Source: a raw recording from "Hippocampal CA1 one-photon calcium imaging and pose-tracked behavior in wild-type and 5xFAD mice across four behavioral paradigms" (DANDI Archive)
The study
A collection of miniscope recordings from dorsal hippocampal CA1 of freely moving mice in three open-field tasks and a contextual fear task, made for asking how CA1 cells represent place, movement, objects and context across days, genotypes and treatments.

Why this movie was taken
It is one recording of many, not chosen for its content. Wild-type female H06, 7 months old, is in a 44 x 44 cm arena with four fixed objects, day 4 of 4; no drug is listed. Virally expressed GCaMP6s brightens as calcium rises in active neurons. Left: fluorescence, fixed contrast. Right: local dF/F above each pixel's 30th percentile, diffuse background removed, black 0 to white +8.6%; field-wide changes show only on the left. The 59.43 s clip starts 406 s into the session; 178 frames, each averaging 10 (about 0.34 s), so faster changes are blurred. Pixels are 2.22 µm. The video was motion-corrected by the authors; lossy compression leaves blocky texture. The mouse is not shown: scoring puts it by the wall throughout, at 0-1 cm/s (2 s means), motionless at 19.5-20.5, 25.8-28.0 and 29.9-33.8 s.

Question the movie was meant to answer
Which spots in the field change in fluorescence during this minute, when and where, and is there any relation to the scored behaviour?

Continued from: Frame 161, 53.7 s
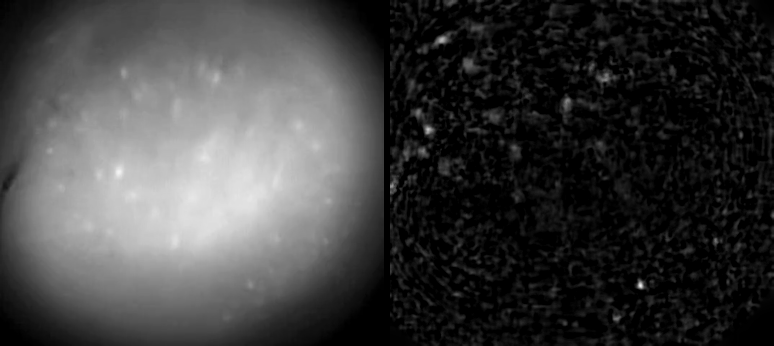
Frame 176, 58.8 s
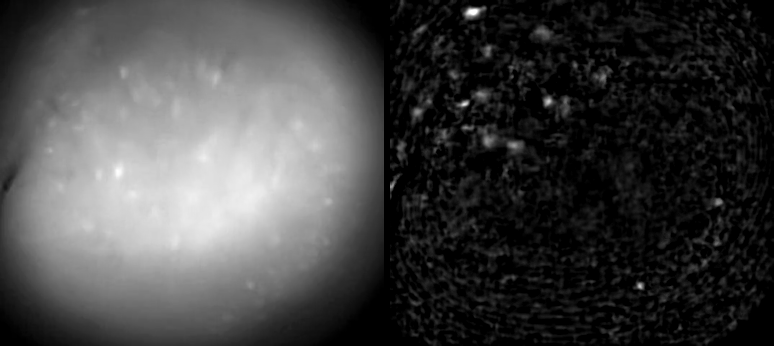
CA1 ends its lull by recruiting neurons in two waves on the side of the field that has been most active. By 55.1–55.4 s a compact inner cell saturates and an elongated cell beside the dark notch, only faint at 54.4 s, becomes bright. Both then dim over about 3 s, as expected when GCaMP6s decays after a burst. Another cell joins at 55.7 s and holds to 57.8 s. The second wave starts at 57.4 s: an edge cell, lit before near 4.7 and 31 s, goes on to saturate, and two smaller cells farther in light up with it. By 58.8 s the first inner cell is weak while a source at the site of the earlier core's strong cell has emerged beside it.

Shared input could group the cells of each wave, but the staggered onsets argue against one burst for both. The line along the notch now outlasts its neighbouring cell, so it is probably not that cell's calcium; a vessel or focus change could cause it. The small cell at the opposite edge stays lit, dipping at 55.4 s and recovering, which favours repeated firing. The mouse stays slow and outside scored motionless bouts. Its 2 s mean speed changes from 0 to 1 cm/s only at 58 s, after both waves began, so neither has a behavioural trigger.

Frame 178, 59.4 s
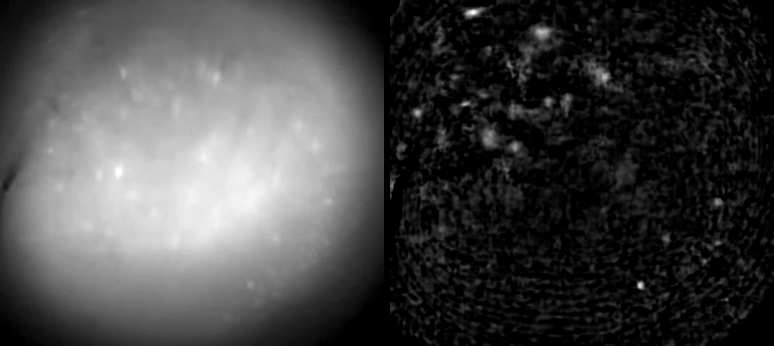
CA1 ends the clip with the second wave waning as calcium signals build in two broader sources. The saturated edge cell shrinks, and the two small cells that lit with it dim unequally, fitting GCaMP6s decay after brief firing. A blurred source near that edge brightens by 59.4 s, and another, over a spot already bright at rest, strengthens at each sample. Both could be deeper neurons starting to fire, but the raw glow also rises and faint mottling spreads, so focus or neuropil may contribute. Of the inner pair, one cell broadens while the other peaks near 59.1 s and then weakens, arguing against a shared optical change alone. The small opposite-edge cell remains bright.

Across the minute, small, changing sets of cells were active with the mouse nearly still by the wall. The raw glow tends to be higher when the 2 s mean speed is 1 rather than 0 cm/s: it rises about 10% here as speed goes up at 58 s, and its largest crest, with the widest recruitment, fell in the 36–42 s run. It also rose near 46 and 52 s at 0 cm/s, so this is a tendency in one short clip. Individual cells fired both inside and outside motionless bouts.

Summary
Dorsal CA1 neurons expressing GCaMP6s brighten when spiking lets calcium in and fade over a second or more as it is cleared and the sensor unbinds. Over this minute, small and changing sets of cells took turns. One cell dominated at 0–9 s while neighbours switched on and off around it, and its site lit again at 10.4–13 s. Small groups followed at 4.7 and 9.1 s, and further sets lit through 28 s with quieter gaps. At 30.2–32.2 s about ten cells joined one after another over roughly 1.7 s. The broadest activity came at 37–43 s: 15–21 sites were lit at once around a strong core cell, against at most about a dozen before, while the whole field glowed about 20% brighter than at 35 s. A far-edge cell then carried a large signal from 43.0 s, near saturation to about 49 s and fading past 54 s. The core cell broadened again at 47 s, an edge pair lit at 50.0 s, and two more waves started at about 55 and 57.4 s. Long plateaus suggest repeated firing, though clipping at the top of the dF/F scale can hide decay.

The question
The movie answers this in part. Which spots changed, and when, is clear for compact transients: the dominant cell (0.0 s), the cell at 20.1 s, the strong core cell (36.6 s onward), the far-edge cell (43.0 s) and the small opposite-edge cell (slowly rising from about 40 s). Most lie on one side of the field. Resting cells keep their positions to about 1 µm or better, so sideways movement explains little; focus, neuropil and deep cells remain possible for diffuse patches and the notch line.

For behaviour, single cells were active both inside and outside motionless bouts, and no cell's onset follows a bout reliably. The field-wide glow does relate to movement: over 2 s bins it averages about 6% higher at 1 than at 0 cm/s (correlation 0.60, more than any shifted alignment gives). Much of this comes from 36–42 s; without it the correlation is 0.36. The same sign appears in another recording of this mouse (0.69) and in two other wild-type mice (0.68 and 0.47), where speeds are higher. Rounded speeds of 0–1 cm/s and one minute cannot show cause, and the glow also rose near 46 and 52 s without scored movement.

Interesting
1. The glow and the widest recruitment coincide with the longest run of slight movement, 36–42 s. The glow could be summed calcium in neuropil and out-of-focus cells rising with arousal or movement, but blood flow or focus could add to it. Confidence is moderate in the association and low in the cause. Test it with unrounded speed, head acceleration and a calcium-independent reference channel over the full session.

2. Some sites are used again with different partners. One inner site lit at 4.7, 20.1, 40.3 and 46.0 s; one edge site at 4.7, 30.6 and 57.8 s; and the core site of 36.6 s returned at 58.8 s beside a different neighbour. Cells may join changing groups. I am confident of the recurrence, less so that each site is one cell. Test it by source extraction and comparison of group membership with shuffled event times.

3. Stillness contained a slow sequence (30.2–32.2 s). Its onsets are too spread for one sharp-wave ripple, so it may be several bursts or a hand-over. In other work CA1 ensembles also synchronise in both immobility and locomotion without association with contralateral ripples [PMC12517686]. It happened once, so confidence is low. Test it with unaveraged frames and a simultaneous field recording across many bouts.

